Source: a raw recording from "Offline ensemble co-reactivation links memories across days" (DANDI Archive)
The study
The authors image hippocampal neurons in mice that explore a neutral chamber, receive weak or strong foot shocks in another chamber two days later, and are then tested in the shock, neutral and a novel chamber. They ask whether activity of neuron groups in rest periods after learning relates to linking memories formed on different days.

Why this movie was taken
It is one of many recordings, here a home-cage period shortly after conditioning with weak (0.25 mA) shocks; no stimulus is given. The clip was not chosen for its content and may be uneventful. Adult male wild-type C57BL/6J mouse Ca_EEG3-4, freely moving, with EEG/EMG; dorsal CA1 filmed by one-photon head-mounted Miniscope through a GRIN lens. Neurons express GCaMP6f (AAV1-Syn), brighter when calcium rises. Left: fluorescence, vessels dark. Right: dF/F against each pixel's 25th percentile in the clip (-3.6% black, +46.7% white); active neurons are bright spots, but brain movement can also outline vessels. 173 frames, 0 to 57.75 s, about 0.34 s apart, each averaging 10 raw frames; pixels binned 2x2; no motion or bleaching correction. Scale not recorded. Scored quiet wake: 0.0-27.4 and 33.5-45.5 s; wake: 27.5-33.4 and 45.5-57.7 s.

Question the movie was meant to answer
Which CA1 neurons are active in the home cage after conditioning, when, and does activity differ between quiet wake and wake?

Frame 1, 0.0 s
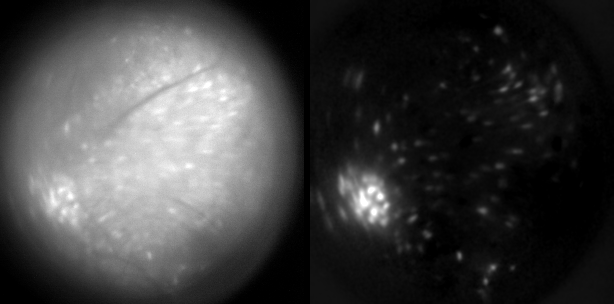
Dorsal CA1 is a thin sheet of tightly packed pyramidal neurons, seen from above through the GRIN lens. When a cell fires a burst, calcium enters through voltage-gated channels and GCaMP6f brightens, then fades over hundreds of milliseconds, so each bright spot marks recent spiking in a soma. The synapsin promoter also permits expression in interneurons. In other work, CA1 cells fire sparsely by place during exploration, and in quiet rest they join brief population bursts, often with sharp-wave ripples, that can reactivate recent experience. Here the mouse is back home after a weak shock, and the question is which cells fire without a stimulus, and whether quiet wake differs from wake.

The clip opens in scored quiet wake with two patterns. Scattered single somata across the field are modestly above their own baseline, as expected of sparse firing. Near one edge, a compact group of neighbouring neurons is strongly elevated together, with separate somata resolved inside a diffuse glow that probably combines neuropil and out-of-focus cells. CA1 neurons coding similar things are not usually clustered this tightly, so this may be a local calcium event, perhaps a spreading wave of the kind reported with viral GCaMP expression. Whether it moves or fades should help decide.

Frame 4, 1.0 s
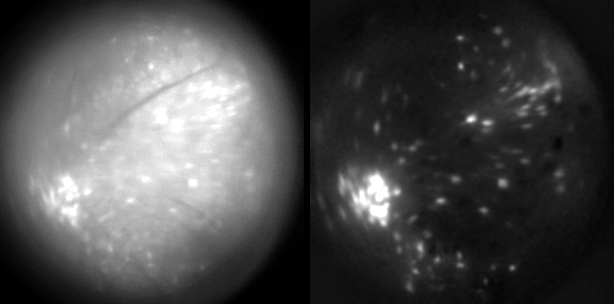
CA1 moves into a broad recruitment during this second of quiet wake. About 25 separated sites begin to brighten by 0.7 or 1.0 s, more than independent firing would predict, though not all at one moment. A mid-field neuron rises from 0.3 s, and a faint process becomes visible beside its soma. Its neighbour and a rounder cell farther off are clearly bright only by 1.0 s. A streaky group near the large vessel's far end also strengthens steadily, and near the far margin more cells brighten than fade. The brain shifts by far less than a soma, so these are calcium changes. One ripple lasts roughly 50-100 ms, so rises over several frames suggest repeated firing or several population bursts; without EEG here, ripples cannot be confirmed.

The diffuse signal between somata also rises, most clearly at 1.0 s, probably in part from dendrites, axons and out-of-focus cells. In the dense edge cluster, the outermost cells decline from the start while those facing mid-field keep strengthening. That inward shift favours a spreading local wave, though one second is too short to settle it.

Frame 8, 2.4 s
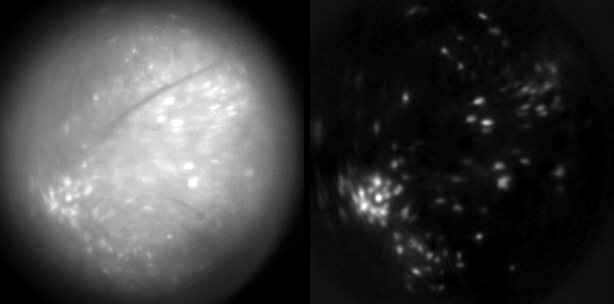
The shared CA1 activity passes its peak, while individual neurons still join one after another. The diffuse signal between somata, high through 1.3 s, has dropped clearly by 2.4 s, probably in part because fewer dendrites, axons and out-of-focus cells are active together. In mid-field, the neuron that led the earlier rise fades as its neighbour strengthens. A third cell beside them appears by 1.7 s and is brighter at 2.4 s, when a neuron next to the persistent round cell also lights up. This turnover suggests successive spiking rather than one synchronous burst.

The edge cluster resolves into separate somata as it decays, but its peak passes inward first. The outermost cells are already falling at 0.3 s, the core peaks around 0.3 s, the cells facing mid-field near 1.0 s, and those just beyond them only at about 1.7 s. The bright mass shifts by roughly one soma width. This order supports slow local spread, resembling the confined calcium waves reported after synapsin-driven viral GCaMP in CA1 (PMC11265795), although the unknown scale prevents a comparison of speed.

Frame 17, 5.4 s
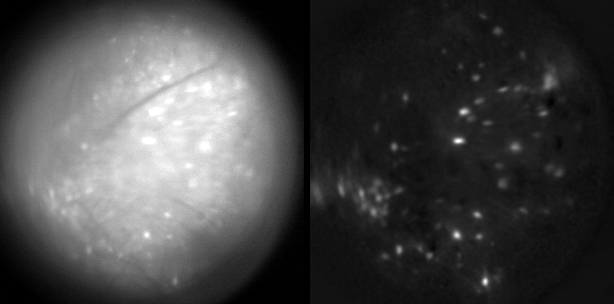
CA1 passes through a lull in which few cells start firing, then adds a modest new set as the earlier cells fade, still in scored quiet wake. The mid-field trio falls smoothly, losing more than half its signal by 4.4 s. Near it, two previously quiet neurons start rising at 4.4 s and are strong at 5.0-5.4 s, which suggests sustained or repeated spiking. Between 4.7 and 5.4 s, several widely separated somata brighten as the diffuse signal rises, so a new bout of network drive is possible. However, the diffuse signal also jumps by about 4% near 3.0 and 3.7 s with almost no cell joining, so it is not a reliable measure of shared firing by itself. Whether this includes ripples or reactivation cannot be judged here.

The edge cluster fades over about three more seconds, with one cell briefly recovering at 4.4 s. This pace matches the isolated mid-field cells, so the cluster needs no prolonged firing of its own. Its outer margin brightens weakly and on and off from 4.4 s, more like a separate bout than a continuation of the inward spread.

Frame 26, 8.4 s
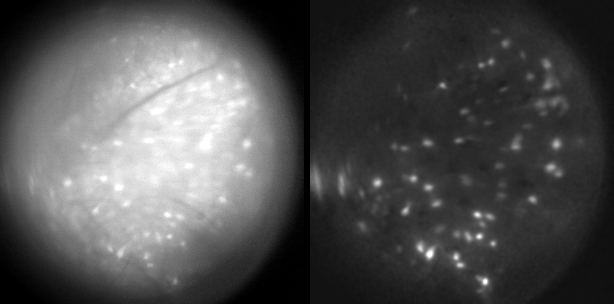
CA1 moves from staggered firing to another broad recruitment, still in scored quiet wake. At 6.4 s one neuron near the field margin, already active, surges with a surrounding glow that shrinks back by 8.1 s. An intense burst with light from its dendrites or out-of-focus neighbours is the likely cause. The mid-field neuron also peaks about then, the group at the large vessel's far end strengthens, and an adjacent mid-field cell joins as the first fades.

Separated somata begin to light up from 7.4 s, and about 17 sites start by 8.1 or 8.4 s as the diffuse signal rises. Fewer cells are lit than at 1-2 s, but the start is abrupt. The brain shifts by much less than a soma, so widespread firing is more likely than movement. Such near-synchrony would suit a ripple-associated population burst or a short series of them, but a brief arousal change could also recruit many cells, and without EEG neither can be chosen.

The edge cluster's inner cells nearly vanish while its outermost patches brighten, dim near 7 s and brighten again near 8 s. Two separate bouts explain this better than a continuous outward shift.

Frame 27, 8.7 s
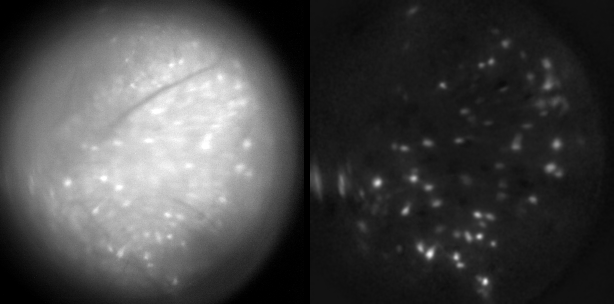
CA1's broad recruitment stops growing and starts to subside, still in quiet wake, with almost the same neurons lit and no clear new starts. The diffuse signal drops by about 4% within one 0.34 s frame, while most somata dim only slightly and stay well above their surroundings. Weakening input to dendrites and axons, with somatic calcium and GCaMP6f decaying more slowly, could explain this. But the fall is nearly even across the whole field and reaches its dim rim, so a change in light or focus may explain much of it. Somewhat deeper falls around the active somata toward the far margin are more likely to be neuropil. The brain shifts far less than a soma.

One neuron on the side of mid-field nearer the edge cluster holds its brightness against this trend, and a faint neighbour appears beside it, which suggests some cells are still firing. A short shared drive followed by decay fits a population burst slightly better than a sustained arousal change, but one frame cannot settle it. The edge cluster's outer patches dim slightly in place.

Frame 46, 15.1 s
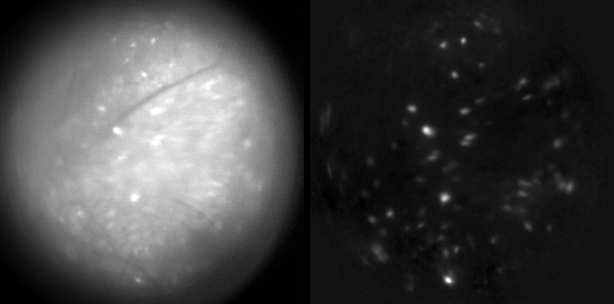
CA1 hands over from one set of active neurons to a largely different one, still in scored quiet wake. The cells of the previous recruitment fade over a few seconds, as isolated neurons in this mouse do, so the fade alone does not show tapering spikes. Meanwhile about 18 scattered sites start at 10.1-10.4 s, so firing also turns over.

Neurons beside the large vessel light up by 12.1 s. At 12.8 s CA1 makes one of its sharpest collective steps: about 16 sites, spread from the vessel to both margins, start within one frame, with the brain almost still. Shared drive is therefore likely, and a population burst or brief arousal could each supply it. A cell at the vessel's inner end is very bright by 13.1 s, and a more distant soma and a neuron near the far margin follow at 13.8-14.1 s. By 15.1 s the diffuse signal and many somata have dimmed, but these three remain bright. Collective steps and separate cell bouts are therefore mixed. Whether these groups replay experience cannot be judged.

The edge cluster's outer patches fade without a visible travelling front.

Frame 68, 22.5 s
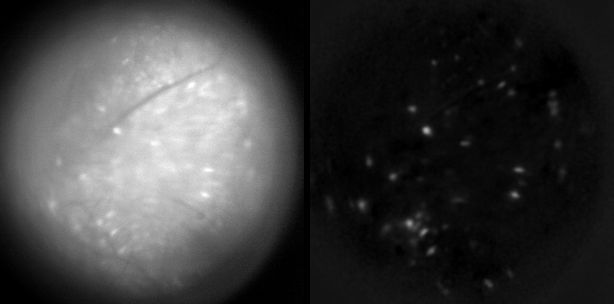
CA1 keeps rotating its active neurons in quiet wake and falls to a sparse level near 21 s, but some cells fire again rather than simply dropping out. The cell at the large vessel's inner end is strongest at about 17-18 s, falls by 20.1 s, then brightens again at 20.8-21.2 s, so it fired at least two bouts. Its neighbour rises from 19.1 s and peaks at 19.8 s, while the first cell is dim, so the two are not simply following one shared drive. An elongated neuron beside the vessel peaks at 18.5 s. The two other neurons prominent at 15.1 s fade within about two seconds.

The diffuse signal is raised around 17.5-18.8 s and low by 21.2 s, which agrees with the smaller number of lit cells. Yet a compact group toward the far margin, led by one cell at about 18.1 s, stays lit from 20.1 to 22.5 s with different members brightest in turn. This resembles the earlier edge cluster in being local, but shows no clear travelling front. Shared local input or overlapping out-of-focus cells could explain it.

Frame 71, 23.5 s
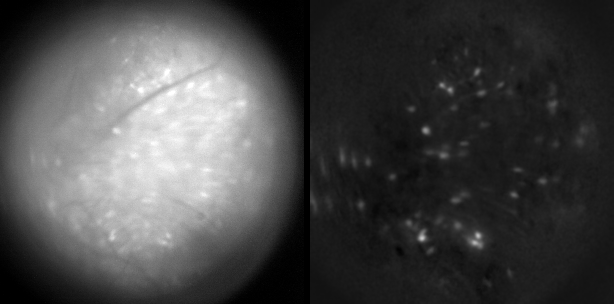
CA1 recruits a new, widely distributed set of neurons in less than a second, still in scored quiet wake, while most of the previous set winds down. Faint new somata appear at several separate sites by 22.8 s, and by 23.2 s a pair beside the large vessel, cells in mid-field and a row at one lateral margin are clearly lit. The diffuse signal rises too, so shared excitatory drive is probable, as at 7.4-8.4 s. The cell at the vessel's inner end only dims gradually, as expected if its firing has slowed.

Recruitment is not fully synchronous. In the compact far-margin group, the earlier lead cell fades as a neighbour brightens, and a tight cluster just beyond is still strengthening at 23.5 s. Distant cells rose first, which argues against local spread alone. Faint vessel outlines indicate slight movement, but it would not explain so many separate new somata. A ripple-associated burst or a brief arousal shift could both fit.

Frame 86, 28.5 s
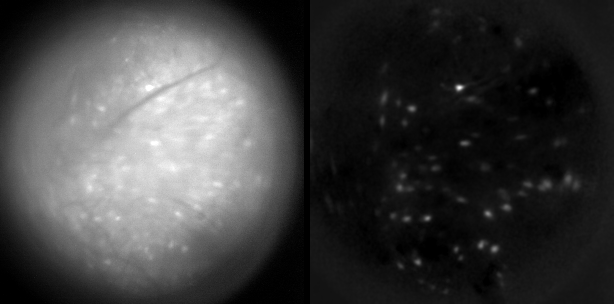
CA1 goes through another recruitment cycle before the scored switch to wake at 27.5 s. The set active at 23.5 s fades from 23.8 s, so that drive was brief, which modestly favours a population burst over a sustained arousal change. At 25.2-25.5 s about 20 sites begin to brighten nearly together, more than independent firing would predict. By 26.2 s these widely separated somata are bright and the diffuse signal is slightly raised, so shared input is likely. The collective start precedes the scored transition by about two seconds, so it could be a burst within quiet wake or the start of arousal.

The diffuse signal then falls, but firing turns over rather than stopping. In a far-margin pair, the leading cell fades as its neighbour catches up. The mid-field soma declines smoothly over two seconds, the ordinary pace for this mouse, so continued firing there need not be assumed. By 28.5 s a neuron beside the large vessel flares and cells join at one lateral margin. One second into wake, sparse firing continues without an abrupt, field-wide change.

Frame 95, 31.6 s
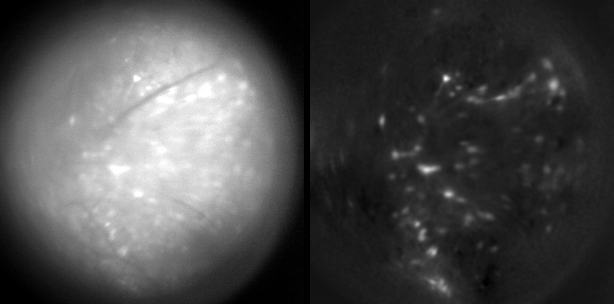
CA1 keeps handing activity from one set of neurons to another during scored wake, much as in quiet wake, and adds an abrupt wider step at the end. A wedge-shaped unit between mid-field and the lateral margin rises from 28.9 s, keeps climbing to a plateau at 30.2-30.9 s and is only dimmer at 31.6 s, so it probably fired repeatedly. A faint process extends from its body; it could be a strongly driven pyramidal cell, an interneuron or several overlapping cells.

As the neuron beside the large vessel fades, its neighbour brightens, then cells near the vessel's far end join by 30.2 s and those between fill in by 31.6 s. That order does not fit a simple spreading front. At 31.6 s some 13 scattered sites, from the vessel to the far margin, start within one frame: a soma near the vessel flares with a thin process, a far-margin cluster strengthens, and the diffuse signal rises. Shared drive, perhaps linked to arousal or movement, is plausible. The brain shifts slightly at this moment, but by less than a tenth of a soma, too little to create this turnover.

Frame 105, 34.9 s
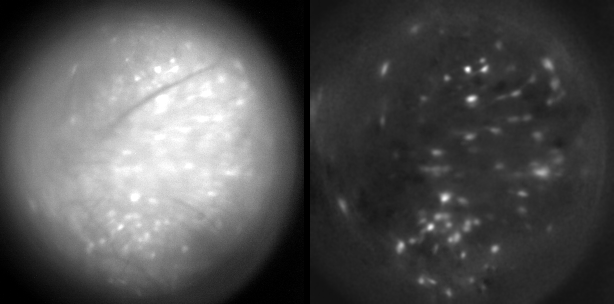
CA1 shifts from piecemeal, local recruitment at the end of wake to a broader spread of activity about a second after scored quiet wake resumes at 33.5 s. Between mid-field and the far margin, one neuron flares at 32.2-32.6 s and then fades smoothly as its neighbours join. By 33.9 s they form a dense patch of separate somata that stays lit to 34.9 s. Because members peak at different times and each fades slowly, staggered firing across the patch is enough to keep it lit. Meanwhile the cell beside the large vessel that fired at 29.5 s becomes intense again by 33.2 s and stays bright, two cells across the vessel strengthen, and the wedge-shaped unit slowly dims.

Between 34.2 and 34.9 s, about 18 scattered sites start over three frames as the diffuse signal rises, including a group at one lateral margin and the mid-field soma last bright near 14 s. The brain shift is far smaller than a soma, so shared excitatory drive is likelier than movement. A population burst fits quiet wake, but similar recruitment occurred near the previous transition, so one switch cannot establish a state difference.

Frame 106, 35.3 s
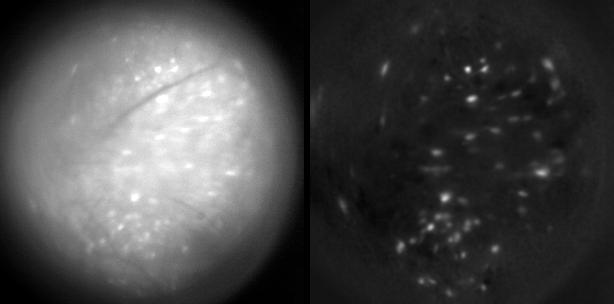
CA1's recruitment stops growing and begins to subside, still in scored quiet wake, with almost the same neurons lit and no clear new starts. The strongest somata, including the mid-field neuron and the cell beside the large vessel, dim only slightly, while weaker ones fade further into the background. Near one lateral margin, the glow around a bright neuron shrinks and its soma stands out, so part of that glow probably came from neuropil or out-of-focus cells.

The diffuse signal drops by nearly 4% within one 0.34 s frame, as at 8.4-8.7 s. Shared drive to dendrites and axons may weaken first while somatic calcium and GCaMP6f decay more slowly. However, the fall is again nearly even over the field and its rim, so a change in light or focus could cause most of it. The deeper loss around the dense far-margin patch is more likely to be tissue calcium. The recurrence is compatible with brief population bursts, but does not confirm them. The patch dims in place, with no sign of spread. One frame cannot separate slow decay from continued firing.

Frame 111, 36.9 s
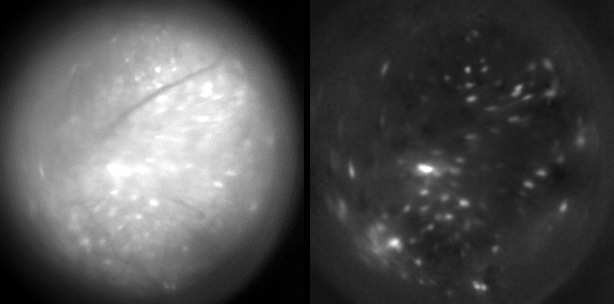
CA1 does not fall silent after the burst. It adds a partly new set of neurons within about 1.5 s, still in scored quiet wake. The mid-field neuron and much of the far-margin patch fade gradually, as expected from slowing firing plus calcium clearance, though some members of the patch brighten in turn. The faint streak left at 35.3 s where the wedge-shaped unit had been becomes a clear soma by 35.9 s and climbs to intense brightness by 36.9 s. Its centre is unchanged but its outline is rounder and tilted, so either the same unit fires a second long bout or an overlapping neighbour takes over. That rise suggests repeated spiking rather than one brief burst. Separate cells at both lateral margins and beside the large vessel join at different times, with the brain almost still.

At 36.6 s, a soma already lit at the patch's outer flank surges, and a fibrous glow appears on its outward side almost within one frame. The texture suggests dendrites and axons, either that neuron's own or local neuropil, though out-of-focus cells could add light. The glow stays local through 36.9 s with no clear spread.

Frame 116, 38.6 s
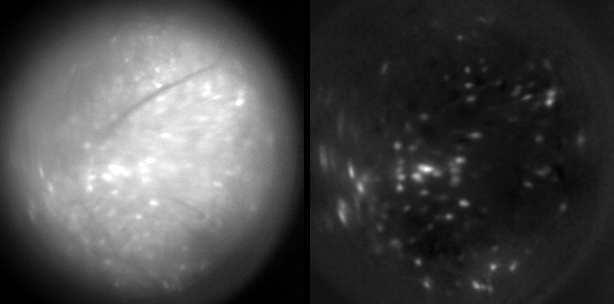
CA1's active set shifts away from the far-margin patch to neurons around the intense mid-field unit and along the nearby lateral margin, still in quiet wake. By 37.3 s the fibrous glow at the patch's flank gives way to separate small somata, which fade over about a second with the bright soma beside them.

As it fades, the neighbouring margin becomes active. At 37.3 s a new diffuse glow reaches from the mid-field unit toward the lateral margin, including the margin where the opening edge cluster lay. A row of somata within the glow appears faintly, then strengthens through 37.9-38.3 s as the glow fades, and the outer margin cells also reach their maximum then. An adjacent cell and a group on the opposite side of the unit join too. This flank-to-margin order allows local spread, but the glow around mid-field rises at the same time and no continuous front is visible, so brief shared input followed by somatic spiking fits as well. Distant neurons near the vessel's far end and, from 37.9 s, at the far margin also light up, so recruitment is not purely local. Brain movement is slight.

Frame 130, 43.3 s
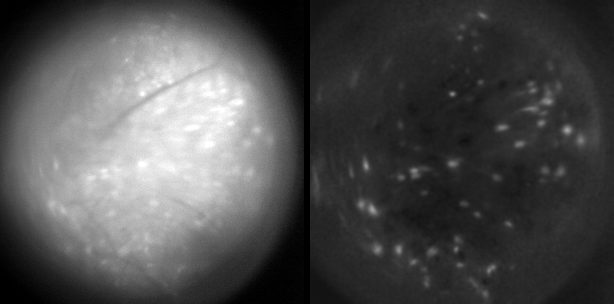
CA1 winds down the mid-field and lateral-margin activity over about four seconds while new cells join in steps, still in scored quiet wake. The mid-field unit keeps fading while its neighbour peaks at 39.3 s. Both stay visible past 41 s, but their smooth decline matches the slow fade of most cells here, so continued spiking need not be assumed.

Other neurons fire meanwhile. A far-margin cell flares at 39.3 s, and a string of cells nearby lights up by 40.3 s as neurons near the vessel's far end strengthen. The most abrupt step comes at 41.3-41.6 s, when about 15 separated sites start as the diffuse signal jumps. They include an elongated unit between mid-field and the vessel's far end, a cell next to the vessel and a pair toward the far margin.

From 42.6 to 43.3 s a more gradual set follows, mainly at the lateral margin, far margin and vessel end, with another diffuse rise. The bright lateral cells mostly differ from those at 38.6 s. The first step comes four seconds before scored wake and the second two seconds before, so population bursts or early arousal could each explain them.

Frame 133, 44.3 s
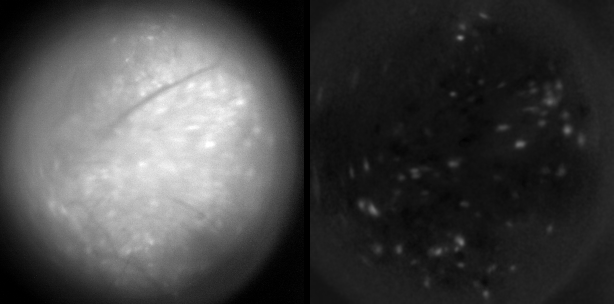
CA1's recruitment winds down before the scored switch to wake at 45.5 s, which modestly favours brief bursts over the start of sustained arousal. A few late cells between mid-field and a lateral margin appear faintly at 43.6 s, then fade. The diffuse signal between somata drops mainly from 44.0 to 44.3 s as most somata dim in place, including the lateral-margin pair. Weakening shared drive followed by slower somatic calcium and GCaMP6f decay could explain this, but the drop is nearly even across the field and its rim, so a light or focus change is at least as likely.

Some neurons go against the decline. A soma on the other side of the large vessel brightens through 44.0 s and then eases. At 44.3 s, two nearby sites at the far margin flare within one frame, each beside or over cells already lit, while the background is at its lowest. Local or cell-specific spiking is therefore likelier than a new network-wide burst, and the brain is almost still.

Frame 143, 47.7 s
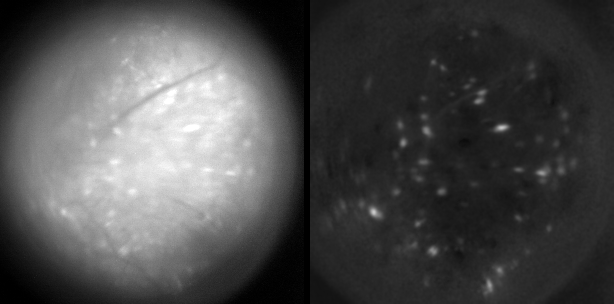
CA1 turns over much of its active set across the scored switch to wake at 45.5 s, but the change starts before the switch. A neuron between mid-field and the far margin appears by 45.0 s, peaks at 45.3 s with a short-lived halo, probably its dendrites or local neuropil, and then fades. A far-margin soma also strengthens by 45.3 s.

Once wake is scored, the elongated unit surges between 46.0 and 46.7 s, and neurons beside the large vessel and at both sides of mid-field join. Yet the diffuse signal is low at 46.7-47.0 s, unlike in earlier broad recruitments. This suggests separate cells spiking with little shared drive, though a field-wide light change could lower the background. Faint vessel streaks indicate slight movement.

At one lateral margin, where the opening edge cluster lay, outer cells join the bright pair by 45.3 s and stay lit as the inner ones dim. An inner cell then flares at 47.7 s. This outer-to-inner order resembles the opening event, although the two phases are separate and no continuous front is seen. A far-margin cluster's local glow peaks near 47.0 s and shrinks in place, suggesting focal co-activation.

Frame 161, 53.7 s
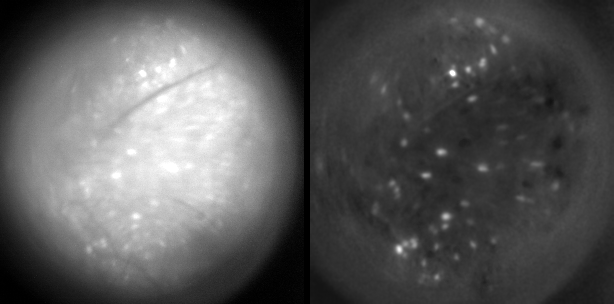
CA1 hands activity from margin neurons to a group across the large vessel during scored wake, mostly through overlapping bouts rather than one field-wide burst. The inner lateral-margin cell and a neuron at the vessel's inner end, the same site that fired repeatedly at 13-21 s, peak around 48.7 s. They then fade over two to three seconds, the usual pace of calcium and GCaMP6f clearance here. A compact far-margin cluster also flares by 48.7 s but stays lit to 53.7 s as its brightest member changes, which requires renewed spiking or prolonged calcium elevation.

Across the vessel, several somata emerge at 50.7 s and are intense by 51.7 s. Streaked dark edges at 50.7 s indicate brain movement, but it is about a tenth of a soma and the somata persist after it subsides, so the activity is probably real; movement-related drive is possible. Separate mid-field cells join between 51.7 and 53.7 s, and others brighten beyond the vessel group. The diffuse rise at 53.7 s is strongest toward the periphery, so a light or focus change could contribute as well as neuropil activity.

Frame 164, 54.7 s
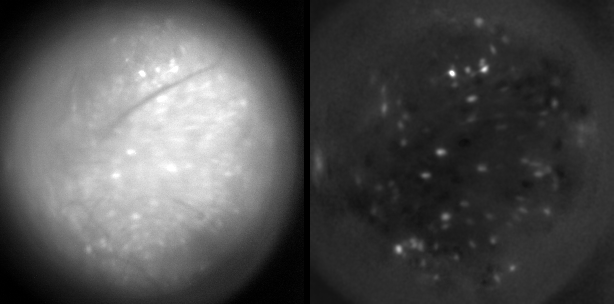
CA1 lets the broad activity of 53.7 s subside while a few neurons start firing on their own schedule, still in scored wake. The three brightest mid-field somata dim only gradually, consistent with tapering spiking plus slow calcium and GCaMP6f clearance. Across the large vessel, the brightest cell stays intense, so it is probably still firing. A soma farther along that group emerges at 54.1 s and climbs through 54.7 s as the cell touching it fades. This offset favours separate inputs or spiking histories over one drive shared by the group.

New activity is also scattered elsewhere: an elongated unit near one lateral margin strengthens as the neuron beside it fades, several cells join on the opposite side, and a far-margin soma is clear by 54.4 s. Meanwhile the diffuse signal falls over the whole second, including toward the periphery. The faint vessel outline at 53.7 s also disappears, so brain movement or focus probably contributed to that earlier rise alongside neuropil.

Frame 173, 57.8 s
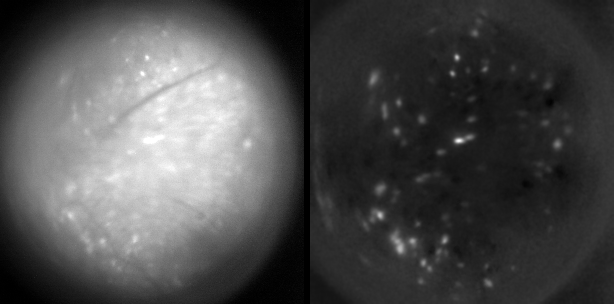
CA1 ends the clip with one more broad recruitment, now in scored wake, concentrated in an arc of neurons at the margin away from the large vessel. First, a mid-field neuron on the near side of that vessel brightens with a thin process and peaks near 55.7 s; it lies at the site that led the first rise at 1.0 s. About 19 scattered sites start at 56.1-56.4 s, including the arc, cells at the vessel's inner end and the opposite lateral margin, so shared drive is likelier than purely local spread. A second mid-field neuron, previously intense at 5.4 s, becomes intense again by 56.7 s, and its neighbour joins at 57.1 s.

Diffuse glow around the arc peaks near 57.1 s and clears by 57.8 s while most somata persist. This fall is stronger there than elsewhere, so local neuropil probably subsides before somatic calcium and GCaMP6f.

Similar recruitment, turnover and decay occur in quiet wake and wake. Across about 280 sites, activity starts about as often in both, near 2.4 times per site per minute. One minute cannot establish equality, and linking bursts to ripples or memory needs EEG and longer recordings.

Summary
Dorsal CA1 neurons, mostly pyramidal cells, spike in sparse, changing combinations. Calcium entry brightens GCaMP6f, which here fades slowly, with a half-time of about 1.5 s in most somata. In CA1 dendrites in slices it is about 0.3 s after five spikes (PMC5138832). A two-second fade therefore does not by itself show continued firing. The clip opens with scattered somata and one intense edge cluster, whose peak passes from outer to inner cells in under two seconds. Widely separated neurons start together most clearly at 0.7-1.0, 12.8, 25.2-25.5 and 56.1-56.4 s, with weaker steps near 8.1, 10.1, 23, 31.6 and 41.6 s, so shared excitatory drive is likely. Between these episodes, activity passes between neighbours and distant groups. Most of the active set changes between 8.7, 31.6, 43.3 and 57.8 s, yet some sites fire again much later: two mid-field neurons active at 1.0 and 5.4 s return at 55-57 s. Population bursts could explain the brief episodes, but arousal or movement remain possible.

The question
Partly. The movie shows which sites become active and when: scattered somata plus the edge cluster at 0.0 s, a distributed set at 8.7 s, neurons near the vessel and a wedge-shaped unit at 31.6 s, lateral-margin and vessel-end cells at 43.3 s, and a mid-field pair with a marginal arc at 57.8 s. It gives no clear state difference. Across about 280 sites, starts occur about 2.4 times per site per minute in both states. Slightly more sites are lit in quiet wake (14% versus 11%), but no more than chance placement of the state periods could give. Collective steps occur in quiet wake and wake, and those at 25 and 41.6 s precede the scored switches by two to four seconds. The clip is one minute from one mouse, and movement and light changes were not corrected, though shifts stayed near a tenth of a soma. It cannot test ripples, reactivation or memory linking.

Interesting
1. The edge cluster activates from outside inward at 0-2 s, and the same margin is active again near 37-39, 43-49 and 57 s. It also flares, with outer cells rising first, in this mouse's home-cage recording before any shock and in its later memory test. This resembles confined calcium waves reported after AAV-synapsin indicator expression in CA1 (PMC11265795), but shared local input is possible. Recurrence is fairly certain, the cause is not. Test: map spread in longer recordings with a known scale, compare lower viral doses, and inspect EEG and histology.

2. The diffuse signal can drop within one frame while somata stay bright (8.4-8.7, 34.9-35.3 and 44.0-44.3 s). Shared input to dendrites and axons may end first, but these drops are nearly even across the field, and similar jumps near 3-4 s occur with few cells starting. Confidence in a neuropil cause is low, except for local glows such as the arc's at 57 s. Test: record a calcium-independent reference channel, with two-photon imaging of neuropil and somata aligned to ripples.

3. A fibrous glow flares beside a far-margin soma at 36.6 s and fades over about a second, as the neighbouring margin and mid-field become active from 37.3 s. It could be a dendritic calcium event, local neuropil activation or the start of local spread. The focal onset is clear, its source is uncertain. Test: sparse labelling with fast two-photon imaging of soma and dendrites.

